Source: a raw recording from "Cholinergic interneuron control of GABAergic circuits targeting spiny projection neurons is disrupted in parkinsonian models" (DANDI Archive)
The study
Cholinergic interneurons release acetylcholine in the striatum, which acts on GABAergic interneurons that regulate spiny projection neurons. The authors ask how this circuit works in healthy mice and in Parkinson's disease models.

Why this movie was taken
It is one of many repeated trials, in control and model mice, imaging electrically evoked acetylcholine release; it was not chosen for what it shows. This is a control male C57BL/6 mouse (mouse 1, slice 1, field 3, trial 2), 280 µm sagittal slice, live two-photon imaging at 920 nm of GRAB-ACh3.0, a membrane sensor that brightens when it binds extracellular acetylcholine. Left: fluorescence, fixed contrast. Right: dF/F against the 3 s before the pulse, -20% (black) to +150% (white). The disc is 50 µm across; black corners and central dot are unscanned. 240 frames, about 51 ms apart, 0 to 12.28 s. One electrical pulse is logged at 4.95 s, from a bipolar electrode outside the field. Smoothing over three frames blurs fast timing; fine flicker is photon noise; motion and bleaching are uncorrected. Drug condition of this trial is not given here. No structure is labelled.

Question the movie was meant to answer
Does sensor fluorescence change around the single pulse in this control field, and if so when, where and for how long?

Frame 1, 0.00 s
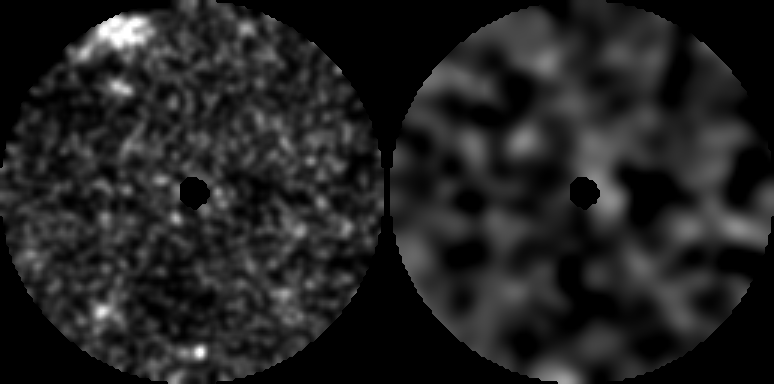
The tissue is striatal neuropil, a dense felt of dendrites, axons and glia in which sparse cholinergic interneurons spread very large, branched axons. From other work, these neurons fire on their own even in slices, and acetylcholine from their varicosities acts on nicotinic receptors, including those on GABAergic interneurons, and on muscarinic receptors, including autoreceptors that restrain further release. Acetylcholinesterase then clears the transmitter quickly. GRAB-ACh3.0 sits in the membrane of expressing cells and brightens when extracellular acetylcholine binds, so it reports transmitter reaching those membranes rather than firing itself. The coming single pulse should test how much acetylcholine local axons release when driven together, and how long it lasts.

Almost five seconds before that pulse, the slice is at rest. The sensor gives a dim, grainy signal across the neuropil, with a few brighter spots and one bright patch at the edge; these are probably sensor-rich membrane or autofluorescent material, and brightness alone does not show release. The dF/F map has scattered patches above and below baseline with no coherent rise, as photon noise would produce. Spontaneous release from tonic firing could hide within it, and any steady acetylcholine is already part of the baseline.

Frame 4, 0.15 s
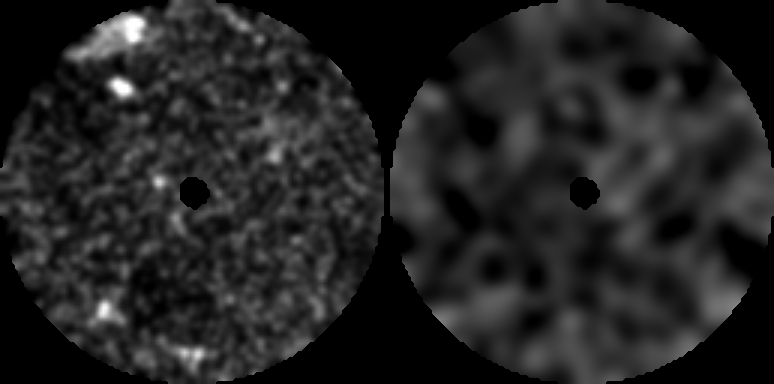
The neuropil stays at rest, with no detectable change in acetylcholine over these 150 ms. The sensor's dF/F patches reshuffle around baseline. One slightly raised patch beside the unscanned centre lasts about 0.1 s and then fades into its surroundings, but three-frame smoothing can stretch photon noise that long, so it is not evidence of release from a varicosity.

The brightest spots and the patch at the edge keep their places, which fits fixed, sensor-rich membrane or autofluorescent material, and their steadiness suggests the tissue is not drifting noticeably. A dim area roughly 10 µm across, in the neuropil near two of the bright spots, also persists. It is probably a cell body, whose interior would hold little membrane sensor, though nothing here identifies the cell. Tonic interneuron firing could continue unseen if each release is small, brief or balanced by cholinesterase.

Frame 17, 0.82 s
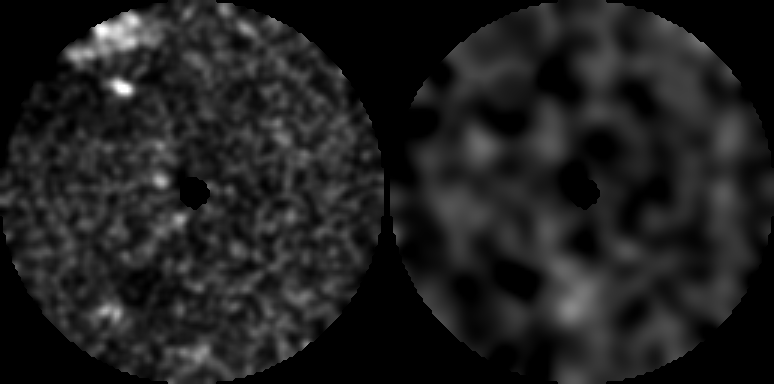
The striatal neuropil remains at rest, with no detectable acetylcholine transient over these 0.67 s. Cholinergic interneurons in slices typically fire at a few spikes per second, so an intact, active axon passing through this field would probably have carried at least one spike in this time. Yet the sensor shows no field-wide rise and no spot that brightens repeatedly. A raised dF/F patch about halfway from the centre to the edge, near the dim presumed cell body, stands out at 0.82 s but is not distinct 0.1 s earlier, so it is no better evidence of release than the other shifting patches.

This does not show that the interneurons are silent. Unsynchronised spikes may each release too little acetylcholine, or cholinesterase may remove it too quickly, to exceed the noise. The bright spots and edge patch stay in place, so the tissue is still steady.

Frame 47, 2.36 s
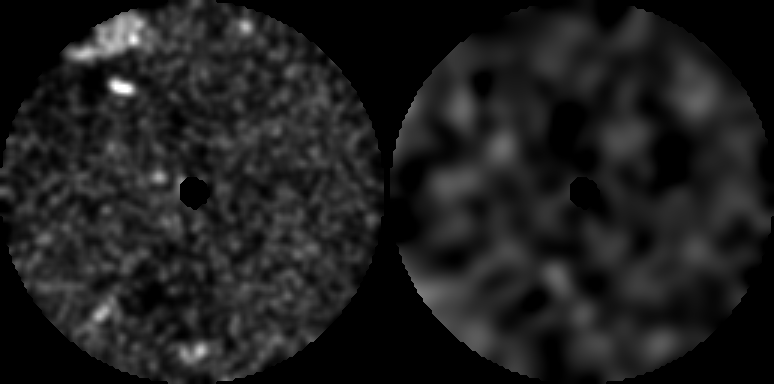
The striatal neuropil is still at rest, and any acetylcholine leaving the interneuron axons remains below detection for another 1.5 s. The raised dF/F patch near the presumed cell body is gone by 1.08 s. A broader one midway to the edge at 1.34 s has gone by 1.59 s, and none spreads or holds its place as synchronised release across many varicosities should.

The dF/F reference period begins at about 1.95 s, and the field has settled to that level only slowly: average fluorescence was about 6% higher in the first half second and eased to baseline by about 1.5 s. A slow fall in acetylcholine tone could do this, but other control fields from this study start 3–5% high and settle in the same way, so bleaching of the sensor as scanning begins is more likely. Once settled, mean sensor occupancy is steady, although a constant tone would be invisible in dF/F. Such a balance would be expected if unsynchronised tonic release is matched by cholinesterase, but a nearly silent axon field would look the same.

The dim area persists among fixed bright spots, which still fits a cell body with little sensor inside it.

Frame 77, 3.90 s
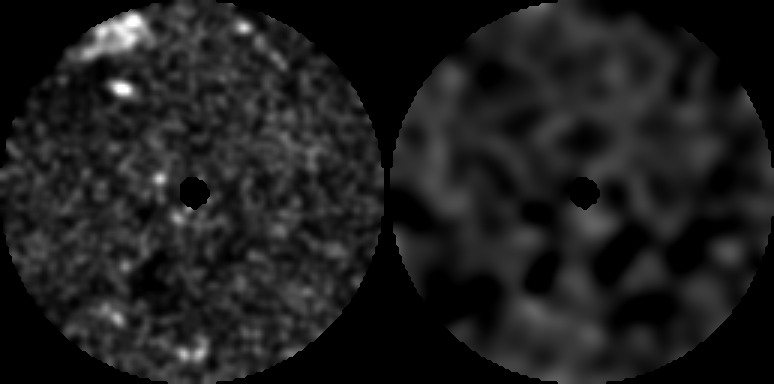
The striatal neuropil stays at rest for another 1.5 s, and with about a second left before the pulse the interneuron axons have produced no detectable acetylcholine transient. Raised sensor patches, such as one below the unscanned centre at 2.62 s and one at the edge at 3.65 s, are gone or indistinct 0.26 s later, and none recurs as a repeatedly active release site should.

This interval lies inside the dF/F reference period, so its average is near zero by construction; the useful evidence is the lack of any trend or synchronous rise within it. Single patches still reach several tens of percent, so release from one varicosity could be lost here, whereas release from many axons together should lift the whole field.

A faint line running from a bright spot near the edge shows at 2.88 and 3.90 s. It is about one and a half times as bright as the neuropil beside it and keeps its place, so it is probably a thin process rich in sensor membrane rather than noise or a release event.

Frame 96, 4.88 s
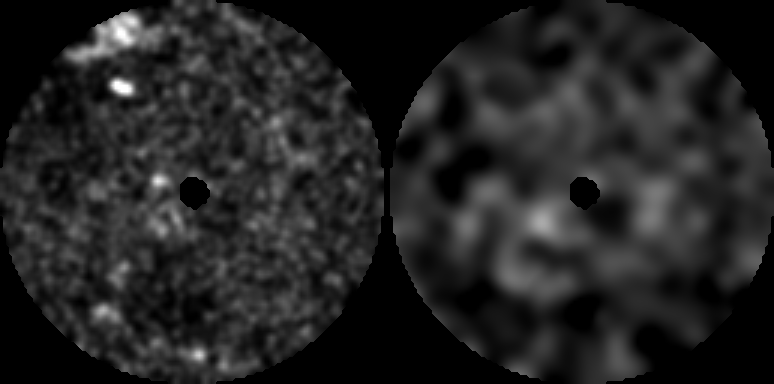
The striatal neuropil is still at rest for most of this last second before the pulse, with acetylcholine below detection. A bright dF/F patch between the centre and the edge reaches about 90% at 4.42 s but is gone by 4.57 s; smoothing alone would give this course to a single noisy scan, so it gives no good evidence of release from a varicosity.

At 4.88 s the sensor looks different: dF/F is raised by about 20% on both sides of the unscanned centre, several times the usual flicker there, while the outer neuropil stays at baseline. The pulse is logged 70 ms later, so evoked release cannot have begun at this time itself. However, three-frame smoothing brings in the next frame, whose scan could include the pulse. The rise is therefore most likely the first trace of evoked acetylcholine displaced earlier, and the same early rise around the centre appears at this time in other control fields from this study; a chance spontaneous release is much less likely.

The faint line near the edge is weaker at 4.88 s, but only by about the size of the flicker, so this does not count against a real process.

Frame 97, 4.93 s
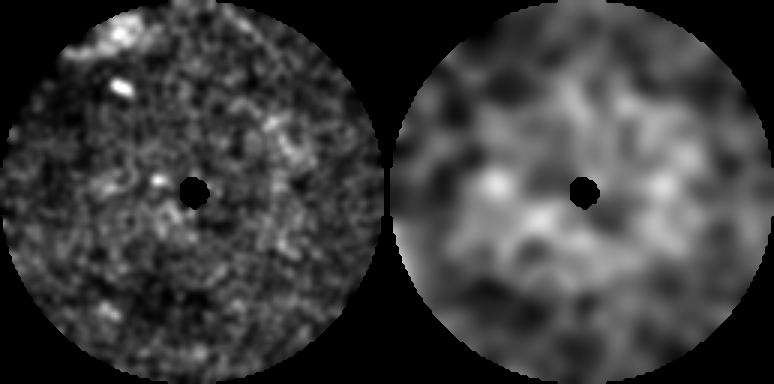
Cholinergic axons are now probably releasing acetylcholine together. Within one 51 ms frame, GRAB-ACh3.0 dF/F climbs from roughly 20% to about 70% in the inner field, with patches near 100% or more, and from baseline to about 25% in the outer field; the raw neuropil signal brightens too. The bright spots stay in place, so tissue movement is an unlikely cause.

The logged pulse falls 20 ms after this time label, so this scan could include it, and smoothing adds the next frame. The raised areas flanking the centre at 4.88 s strengthen here, supporting the view that they were the same response smeared earlier rather than spontaneous release.

A pulse can drive many axons at once, and calcium entry at their varicosities would release transmitter within milliseconds. The outer field lags, but other control fields from this study show the same lag around the same centre, in different tissue. It therefore probably reflects which part of the disc was scanned after the pulse, not acetylcholine spreading outward. Individual hot patches may still be noise.

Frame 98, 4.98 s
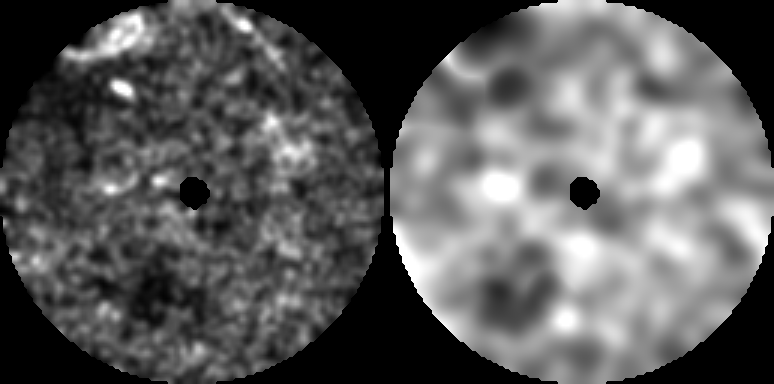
The pulse has now driven acetylcholine release throughout the field. GRAB-ACh3.0 dF/F has climbed to about 85% on average, roughly 70–105% from ring to ring across the disc, with patches above 150%, and the outer neuropil that lagged has largely caught up. Such a rise fits many varicosities releasing nearly together, with overlapping clouds of transmitter. Some hot patches persist from 4.93 s, but they could reflect dense sensor or noise as well as release sites.

The gaps in the response lie mostly over bright structures. The isolated brightest spot, much of the edge patch and a low area over the bright spots beside the presumed cell body rise little, so they probably hold autofluorescent material or sensor that acetylcholine cannot reach; one rim of the edge patch does brighten. The presumed cell body itself is dim but rises by nearly the same fraction as the neuropil, about 80%. That fits sparse sensor membrane above, below or around the cell responding normally.

The faint line near the edge brightens with the neuropil, so it carries working sensor, as a thin process should.

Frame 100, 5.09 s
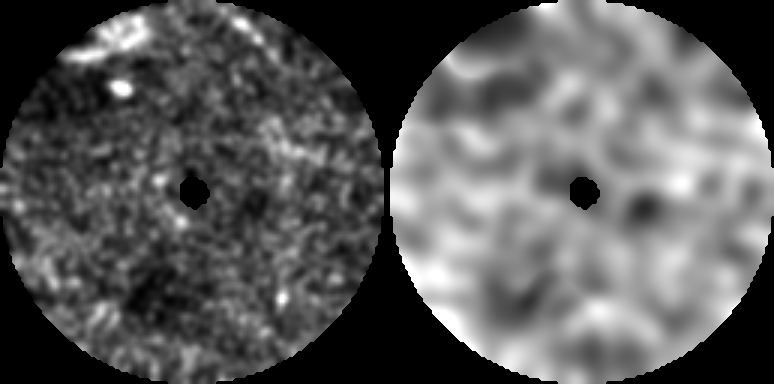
Acetylcholine binding to the sensor reaches its peak across the whole field and begins to fall. Average GRAB-ACh3.0 dF/F is highest at 5.04 s, about 94% and 90 ms after the pulse, and has dropped to about 81% at 5.09 s, a fall many times larger than the field-wide flicker. There is thus no held plateau, and one brief release is enough to explain the course. In other striatal slices, a drug that inhibits cholinesterase prolongs the GRAB-ACh3.0 signal evoked by a single pulse without changing its peak [PMC13449880]. Enzymatic clearance should therefore shape the fall that starts here, together with unbinding from the sensor.

The hottest patches flanking the centre persist at 5.04 s but fade by 5.09 s, while the surrounding neuropil stays raised. Since smoothing shares frames between neighbours, these were probably noise, or brief local peaks, rather than proven release sites. A small low spot beside the centre at 5.09 s is equally uncertain.

The presumed cell body stays dim in raw signal, and the thin line near the edge persists, supporting a real process.

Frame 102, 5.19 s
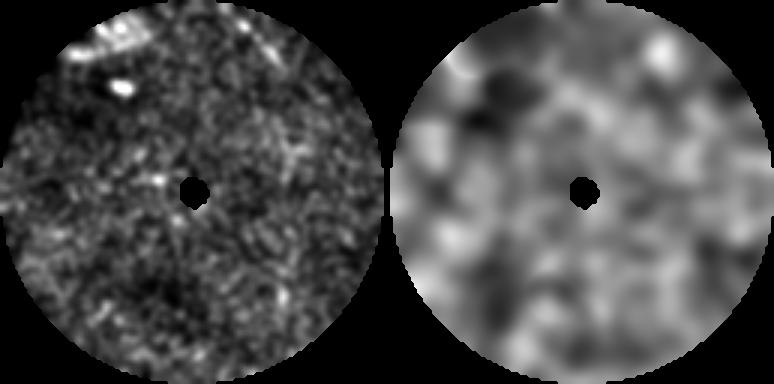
Acetylcholine keeps coming off the sensor across the field. GRAB-ACh3.0 dF/F drops from about 80% at 5.09 s to 70% at 5.14 s and 60% at 5.19 s, about 240 ms after the pulse. Cholinesterase has probably already removed much of the free transmitter, with sensor unbinding perhaps slowing the fall; new release seems too weak to hold occupancy up. The loss occurs throughout the neuropil, without a retreating front.

The low spot beside the centre disappears by 5.19 s, so it was probably noise. Two areas stay low in dF/F. One takes in the brightest spot and its surroundings, and the other lies over the bright spots beside the presumed cell body. Stable fluorescence that does not respond to acetylcholine explains them better than a cell interior, because the presumed cell body itself still shows about the same dF/F as the neuropil. A patch on the thin line near the edge stands out at 5.14 and 5.19 s; it could be sensor-rich membrane on that process, but smoothed noise remains possible.

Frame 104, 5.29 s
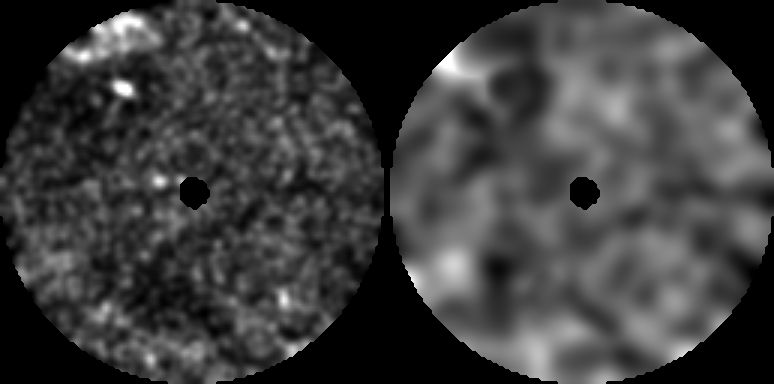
Acetylcholine keeps leaving the sensor across the neuropil. GRAB-ACh3.0 dF/F falls from about 60% to roughly 50% at 5.24 s and 43% at 5.29 s, 340 ms after the pulse. Occupancy has thus about halved in the 200 ms since 5.09 s, with no second rise to suggest another synchronous release. Cholinesterase clearance and sensor unbinding together could produce this fall, though weak continuing release cannot be excluded, and free acetylcholine may have gone much sooner.

The edge patch's rim stays bright, and even brightens, against this trend, but its neighbouring region stays dark, so slight tissue movement or edge noise is as likely as local release. The hot patch on the thin line fades, as unbinding or noise would both predict.

The roundest low dF/F area lies over the brightest spot, as expected where stable, unresponsive fluorescence sits within neuropil that is still raised.

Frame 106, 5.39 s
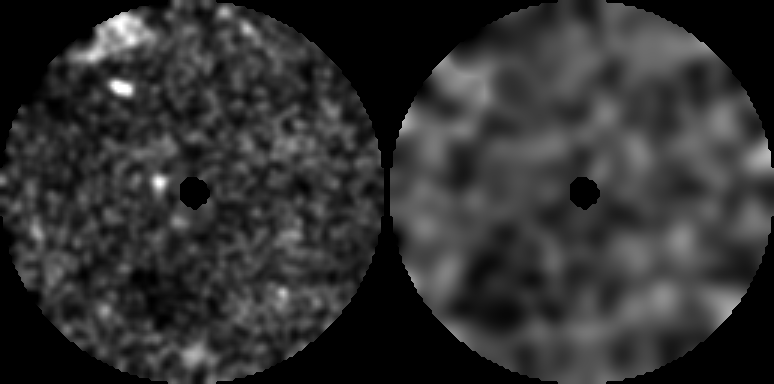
Acetylcholine keeps leaving the sensor, but more slowly: GRAB-ACh3.0 dF/F falls from about 43% to roughly 28% across the field by 5.39 s, 440 ms after the pulse. The shrinking loss per frame fits a roughly exponential decay after one brief release. Weak continuing release could also slow the tail, but no renewed rise supports it, and the neuropil is still above its resting level.

Decline looks uneven beside the dim presumed cell body, where low patches merge and reach about baseline while neighbouring neuropil stays raised. Most of this low area lies over the fixed bright spots there, which responded weakly from the start, so it is no evidence for faster local clearance. The cell body itself, at about 17%, is lower than the field only by an amount its weak, noisy signal could produce.

The edge patch's bright rim fades by 5.39 s, which weakens local release as its cause. The low area over the brightest spot now blends into its surroundings, as expected if the neuropil is falling toward a spot that never responded. The thin line near the edge also dims, consistent with sensor on a process losing acetylcholine.

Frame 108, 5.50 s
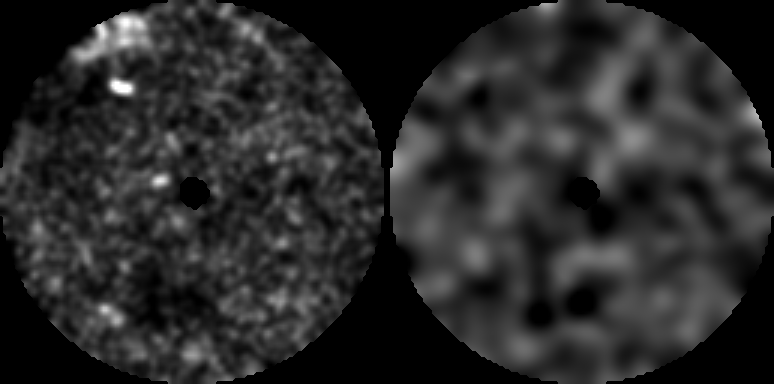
Acetylcholine is still leaving the sensor, and the neuropil is now close to, but not yet at, its resting state. GRAB-ACh3.0 dF/F slips from about 28% to roughly 17% on average by 5.50 s, 550 ms after the pulse. Occupancy has fallen by rather more than half since 5.29 s, slightly faster than over the 200 ms before that. A single decay would give much the same course, so continuing release is not needed to explain the tail, although a weak contribution could still hide in it. How far sensor unbinding stretches the tail beyond the lifetime of free transmitter cannot be told from this signal.

The remaining response is now comparable to the noise: neighbouring patches range from below baseline to about 60%. The low area around the presumed cell body breaks into separate low spots in new places, as noise in weak signal would. A new low spot beside the centre lasts two frames, no longer than smoothing can stretch noise.

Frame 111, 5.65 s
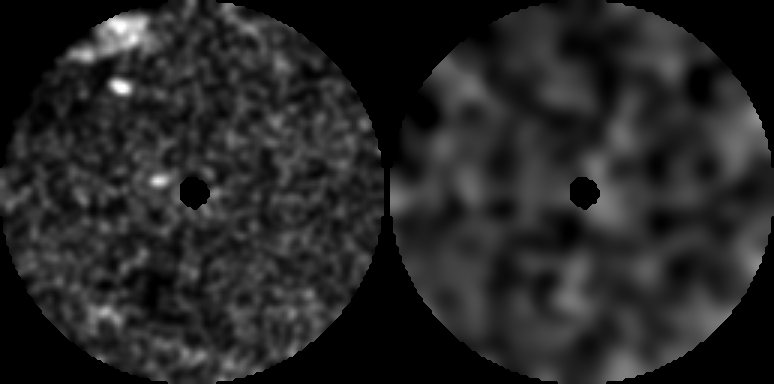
Acetylcholine is still leaving the sensor, but the neuropil now loses only a percent or two per frame, little more than the flicker of the field average. GRAB-ACh3.0 dF/F eases from about 17% to roughly 12% by 5.65 s, 700 ms after the pulse, with most of the field still slightly above rest. This continues the earlier decay without a second rise, so the interneuron axons give no sign of another synchronous release. The small residue probably reflects the last transmitter still on the sensor, though weak tonic release returning after the pulse could contribute.

A raised patch between the centre and the edge persists from 5.50 to 5.60 s but fades by 5.65 s, too brief under smoothing to prove a release site. The low spots beside the centre and at the presumed cell body also disappear or shift, so they were probably noise. The thin line near the edge is hard to pick out by eye, but it has only returned to about its pre-pulse brightness, as a process whose sensor has lost most of its acetylcholine should.

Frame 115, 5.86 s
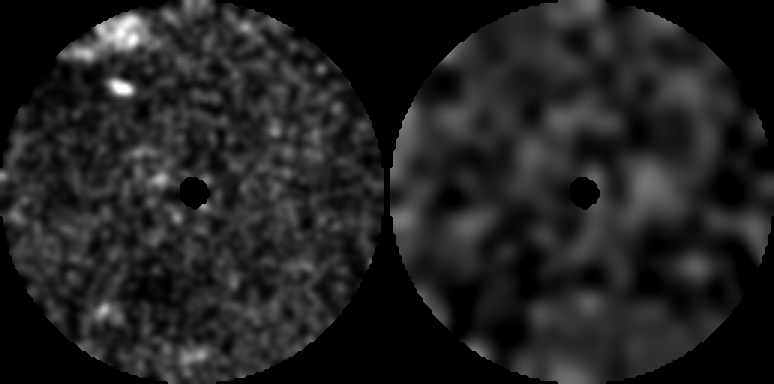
The neuropil has almost returned to rest, and little acetylcholine remains on the sensor. GRAB-ACh3.0 dF/F eases from roughly 12% to about 6% on average by 5.86 s, 910 ms after the pulse. That small, steady fall fits the tail of the same decay. The last unbinding from sensor, a little tonic release or a small baseline error could each leave this residue. No second field-wide rise appears, so the interneuron axons show no sign of a synchronised rebound.

A raised patch between the centre and the edge appears at 5.81 s and strengthens at 5.86 s. Spontaneous release is possible, but two frames sharing smoothed data cannot establish it. The bright spot beside the centre dims while keeping its place, by no more than its usual flicker, so noise is likelier than a local change in acetylcholine.

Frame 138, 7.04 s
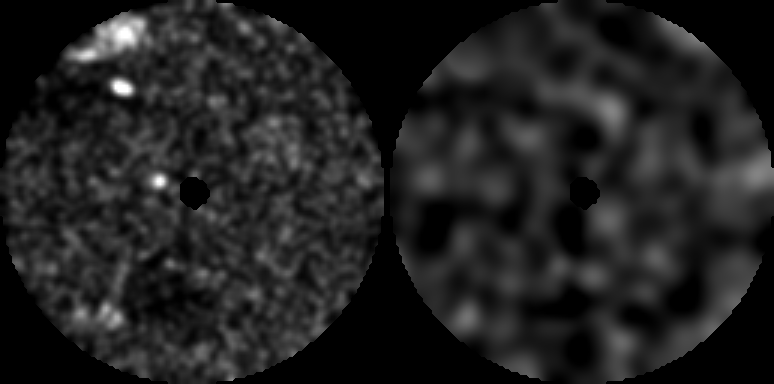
The neuropil is nearly back at rest 2.1 s after the pulse. GRAB-ACh3.0 dF/F holds at about 5–7% until roughly 6.4 s and then wavers between about 2 and 5%. The sensor has therefore released nearly all the evoked acetylcholine, but a residue of a few percent remains across inner and outer neuropil alike. Other control fields from this study had returned to baseline by about this time. The residue could be acetylcholine still slightly above its earlier tone, or a slow baseline shift; it is too small to tell. No second field-wide rise appears, although tonic firing could have resumed, or paused, without showing in this signal.

The raised patch seen at 5.86 s is no longer distinct by 6.06 s. Another, between the centre and the edge, reaches about 75% at 6.22–6.27 s and is gone by 6.42 s; such patches come and go at about the pre-pulse rate, so none marks a release site. The bright spot beside the centre regains its brightness in place, which also argues against a local acetylcholine change.

The thin line near the edge is faintly visible at 7.04 s, at its usual resting brightness.

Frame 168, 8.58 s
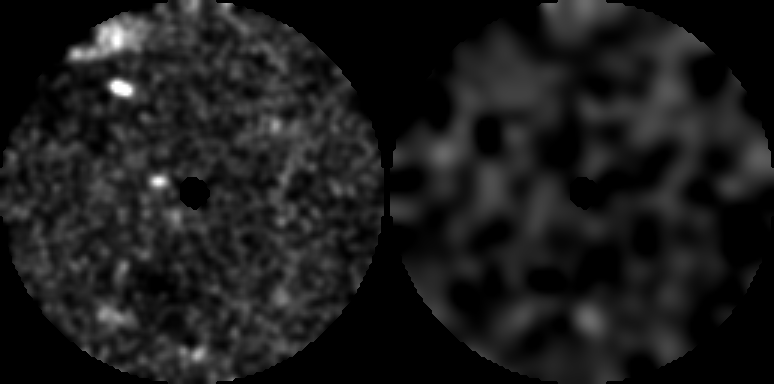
The neuropil settles fully to rest, and the interneuron axons produce no detectable acetylcholine transient up to 3.6 s after the pulse. GRAB-ACh3.0 dF/F eases from about 4–5% near 7 s to about 2% near 8 s and is at or just below baseline at 8.58 s. The evoked acetylcholine has therefore come off the sensor without a delayed rebound or a clear dip below rest, although a small change in tonic release would be hidden by noise.

One small spot just below the unscanned centre shows at 7.30 and 7.81 s and more faintly afterwards, in the same place. It was there before the pulse too, at the head of a chain of bright spots that runs toward the presumed cell body. Repeated local release could make it flicker, but a fixed fluorescent structure with photon noise is likelier, because dF/F there shows no strong matching rise.

The thin line near the edge is clear again at 7.55 s and only partly visible at 8.58 s, with acetylcholine low throughout. At rest its visibility varies with noise around a steady brightness, as expected of a fixed process.

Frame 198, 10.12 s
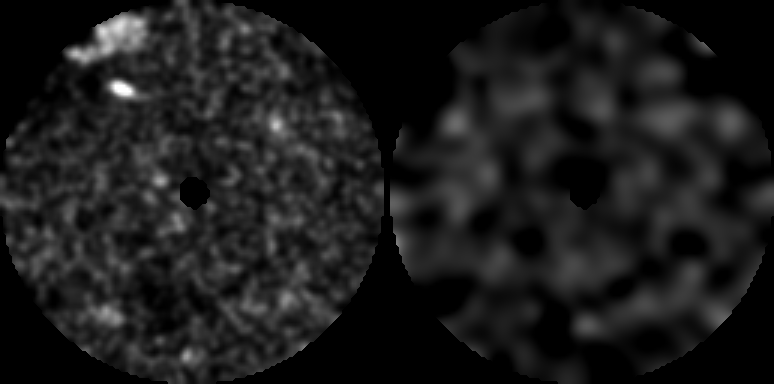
The neuropil stays at rest, and the interneuron axons produce no detectable acetylcholine transient up to 5.2 s after the pulse. GRAB-ACh3.0 dF/F averages within a few percent of baseline but drifts slightly down, to about -2% around 10.1 s. A falling acetylcholine tone could do this, but other control fields from this study drift down at least as much over the same time, so slow bleaching of the sensor is likelier. Small changes in tonic release would stay hidden within it.

A raised dF/F patch at the edge at 9.35 s is gone by 9.61 s, so it gives no good evidence of local release. The bright spot beside the centre weakens at 8.84 s, recovers by 9.61 s and is faint again at 10.12 s, always in place. These repeated dips without a pulse strengthen the reading of noise or slight focus shifts. The presumed cell body remains dim, as expected of a fixed structure with little sensor inside.

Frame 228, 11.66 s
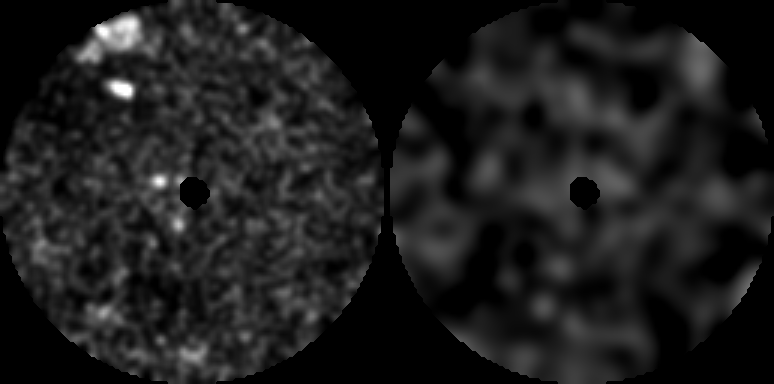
The neuropil stays at rest up to 6.7 s after the pulse, and the interneuron axons produce no detectable acetylcholine transient. Average GRAB-ACh3.0 dF/F sits about 2–3% below baseline: it is about -3% at 11.41 s and near zero at 11.66 s. This continues the slow downward drift, for which bleaching remains likelier than a loss of tone because other control fields drift in the same way. The evoked signal took about half a second to fade to a quarter of its peak, so another release of that size would have been hard to miss here. Small, unsynchronised tonic release could still go undetected.

Low areas around the unscanned centre at 11.15 and 11.41 s give way to slightly raised neuropil at 11.66 s, a change no larger than the flicker. The small spot just below the centre returns in place at 11.66 s without a strong dF/F rise, which again fits a fixed structure better than a repeatedly active release site.

